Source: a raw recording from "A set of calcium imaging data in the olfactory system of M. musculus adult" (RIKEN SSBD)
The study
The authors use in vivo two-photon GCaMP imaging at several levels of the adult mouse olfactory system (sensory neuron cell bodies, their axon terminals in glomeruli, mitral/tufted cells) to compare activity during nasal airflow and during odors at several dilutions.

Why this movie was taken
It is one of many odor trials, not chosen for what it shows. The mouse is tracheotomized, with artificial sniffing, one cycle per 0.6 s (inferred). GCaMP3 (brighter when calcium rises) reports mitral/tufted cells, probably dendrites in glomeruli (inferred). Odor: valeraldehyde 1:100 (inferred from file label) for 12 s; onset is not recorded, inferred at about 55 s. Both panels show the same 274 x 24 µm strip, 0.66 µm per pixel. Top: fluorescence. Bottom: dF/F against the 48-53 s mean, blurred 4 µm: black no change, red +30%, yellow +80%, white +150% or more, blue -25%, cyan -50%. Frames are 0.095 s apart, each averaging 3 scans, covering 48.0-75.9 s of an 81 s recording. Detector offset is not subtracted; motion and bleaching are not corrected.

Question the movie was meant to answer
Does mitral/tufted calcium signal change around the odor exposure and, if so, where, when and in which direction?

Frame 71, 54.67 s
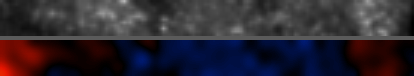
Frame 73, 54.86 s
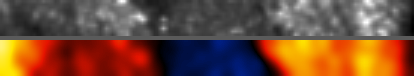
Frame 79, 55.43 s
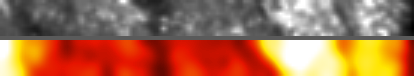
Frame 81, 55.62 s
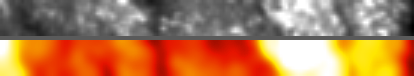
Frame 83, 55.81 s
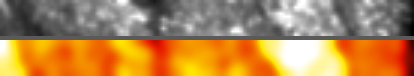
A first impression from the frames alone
Two regions with similar odor responses move in opposite directions after odor. Both join late, both reach about +40 to +60% in the first sniffs and both swing from near baseline to about +20 to +25% late in the odor. After about 67 s the middle stays below its pre-odor level, whereas the brighter neuropil pulses above it. Odor response size thus does not predict the after-effect. The drop on the middle's side is also of similar size in the neighbor, which had responded several times more strongly. This weakens explanations based only on each tuft's own calcium load, and suggests, as inference, receptor-specific adaptation or circuit inhibition shared by groups of glomeruli.

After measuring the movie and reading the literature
After odor, neighboring glomeruli go opposite ways
After a 12-second odor, two neighboring regions of one mouse's olfactory bulb split in 4 of 4 trials, one staying above its starting level and the other below it; they had brightened about equally in the first trial examined, but their timing within each sniff already differed during the odor.

In the olfactory bulb each glomerulus collects input from one receptor type, and many here pulse with every artificial sniff even without odor. The first reader saw two neighboring regions, brightening similarly to valeraldehyde, part afterwards.

The parting is real in 4 of 4 trials of one field. In the main movie the bright neuropil ended at +23% and the middle at -31%; in the other three, +22 to +33% and -14 to -18%. Whole-sniff averages before and after do not overlap in any trial, and randomly placed patches agree. Drift, focus, bleaching, clipping and the display processing do not explain it.

The premise of similar responses is weaker. Mean odor response matched in the main movie (31 vs 31%), roughly in two more, and not in the last (33 vs 13%). The middle also dips as odor arrives and joins later. Timing separates the regions most. They pulse nearly together before odor. Then the bright region's pulse is delayed by 105-114 degrees, reaching 152-156 after odor, in 4 of 4 trials. The middle shifts less and returns to within 14 degrees, with smaller pulses.

The case against calcium load is mixed. The strong neighbor drops no more than the middle despite a fivefold larger response, but its pulsing is almost gone in the main movie, so it may have reached a floor. The right region argues against load: its deepest drop followed its smallest response. The middle argues for it: its smallest response, in the last trial, came with its smallest drop. Trial order confounds both.

Causes are untested: there is no odor trace, blank or dilution. My best inference, about 45%, is that the left side is still driven by odor as it clears. The left edge leaps, collapses during odor and rebounds. Edge and bright region then peak at similar times, earlier over trials, which suggests a shared drive. Sensitive glomeruli that respond less at high concentration are described. Against this, clear decline of the edge appears in only two trials, and part of the bright region's rise may be haze. Rebound or disinhibition is the main rival. Shared inhibition cannot be tested with so few glomeruli.

The nearest paper opened describes adapting and suppressive mitral/tufted responses with matching glutamate changes; offset responses are also known. Left as new is the pairing of opposite after-effects with different sniff timing in two neighbors. The source paper could not be found and may already show the phase shift.

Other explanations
1. Intrinsic rebound or disinhibition on the left, without residual odor (about 25%). For: bright rises after strong and right bottom out. Against, weakly: bright's late phase began at odor onset. Untested.

2. Receptor-specific adaptation alone (about 10%). For: pulsing nearly vanishes in right. Against: it does not raise bright, and middle dips at onset. Needs sensory-input recording.

3. Inhibition shared by spatial groups alone (about 10%), the first reader's view. For: sharp boundary at the gap. Only about four to six regions on one strip, so clustering is untested.

4. Own calcium load. Mixed result. Against load: rank correlation across 13-px tiles (left edge excluded) -0.07, -0.44, -0.41, -0.38; right drops deepest in the trial with half the load. For load: within middle and strong, trial 5 combines the smallest load with the smallest drop (middle 172 vs 311-403 %·s), and three of four trials show a moderate negative correlation. Trial order confounds both. Equal drops in middle and strong are weak evidence because strong looks floored (SD 1.9% in the main movie).

5. Tilt, focus, bleaching (under 5%). Structure in bright and middle r 0.92-0.97, drift about 1 µm, resting brightness similar in all trials. No structural marker.

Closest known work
Nearest opened: PMC8059884 (passages), glutamate and calcium imaging of mitral/tufted dendrites. Same: diverse adapting, sustained and suppressive glomerular responses, suppression usually with lower glutamate input. Left as new: opposite levels after odor, with different sniff phase, in two neighbors whose mean odor response matched in one trial.

PMC3578271 (passages): OFF responses in 2% and inhibited in 11% of responding glomerular regions. Same kind of event; not neighbors matched in response.

PMC11908152 (passages): mitral/tufted glomeruli responding less at high concentration, correlated with sensitivity. Supports the residual-odor reading; passages read do not cover the post-odor state.

PMC4585128 (passages): after 30 s of odor, later responses are reduced for minutes, attributed to the periphery. Measures test responses, not resting level.

PMC3610170 (passages): offset responses can follow sniff bursts; here the rate stays 1.66-1.67 Hz.

PMC5179112 (passages): modeled inhibition-driven phase shifts. PMC4672005 (passages): latency against concentration and adaptation. Background.

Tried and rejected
Tilt or drift: structure r 0.92-0.97 in bright and middle, 0.82-0.96 elsewhere; shift about 1 µm. Bleaching: resting brightness similar over four trials. Clipping: 0.03%. Sniff-rate change: none. Sniff-clock error: phase flat within windows, shifts within about 2 s of odor onset. Choice of region: random patches agree. Edge scatter as the sole cause: bright pulses more than the edge; some haze remains possible.

Processing: gamma and an unsubtracted offset change percentages, not direction. Averaging three scans (0.095 s) and 4 µm blur cannot make slow opposite shifts or reverse phase in a 0.6 s cycle. The excerpt ends at 75.9 s, so return to baseline is unseen, and the baseline is only 5 s. The narrow strip limits the number of glomeruli.

Not testable: blanks, dilutions, other odors, structural marker. Literature searches found no identical result.

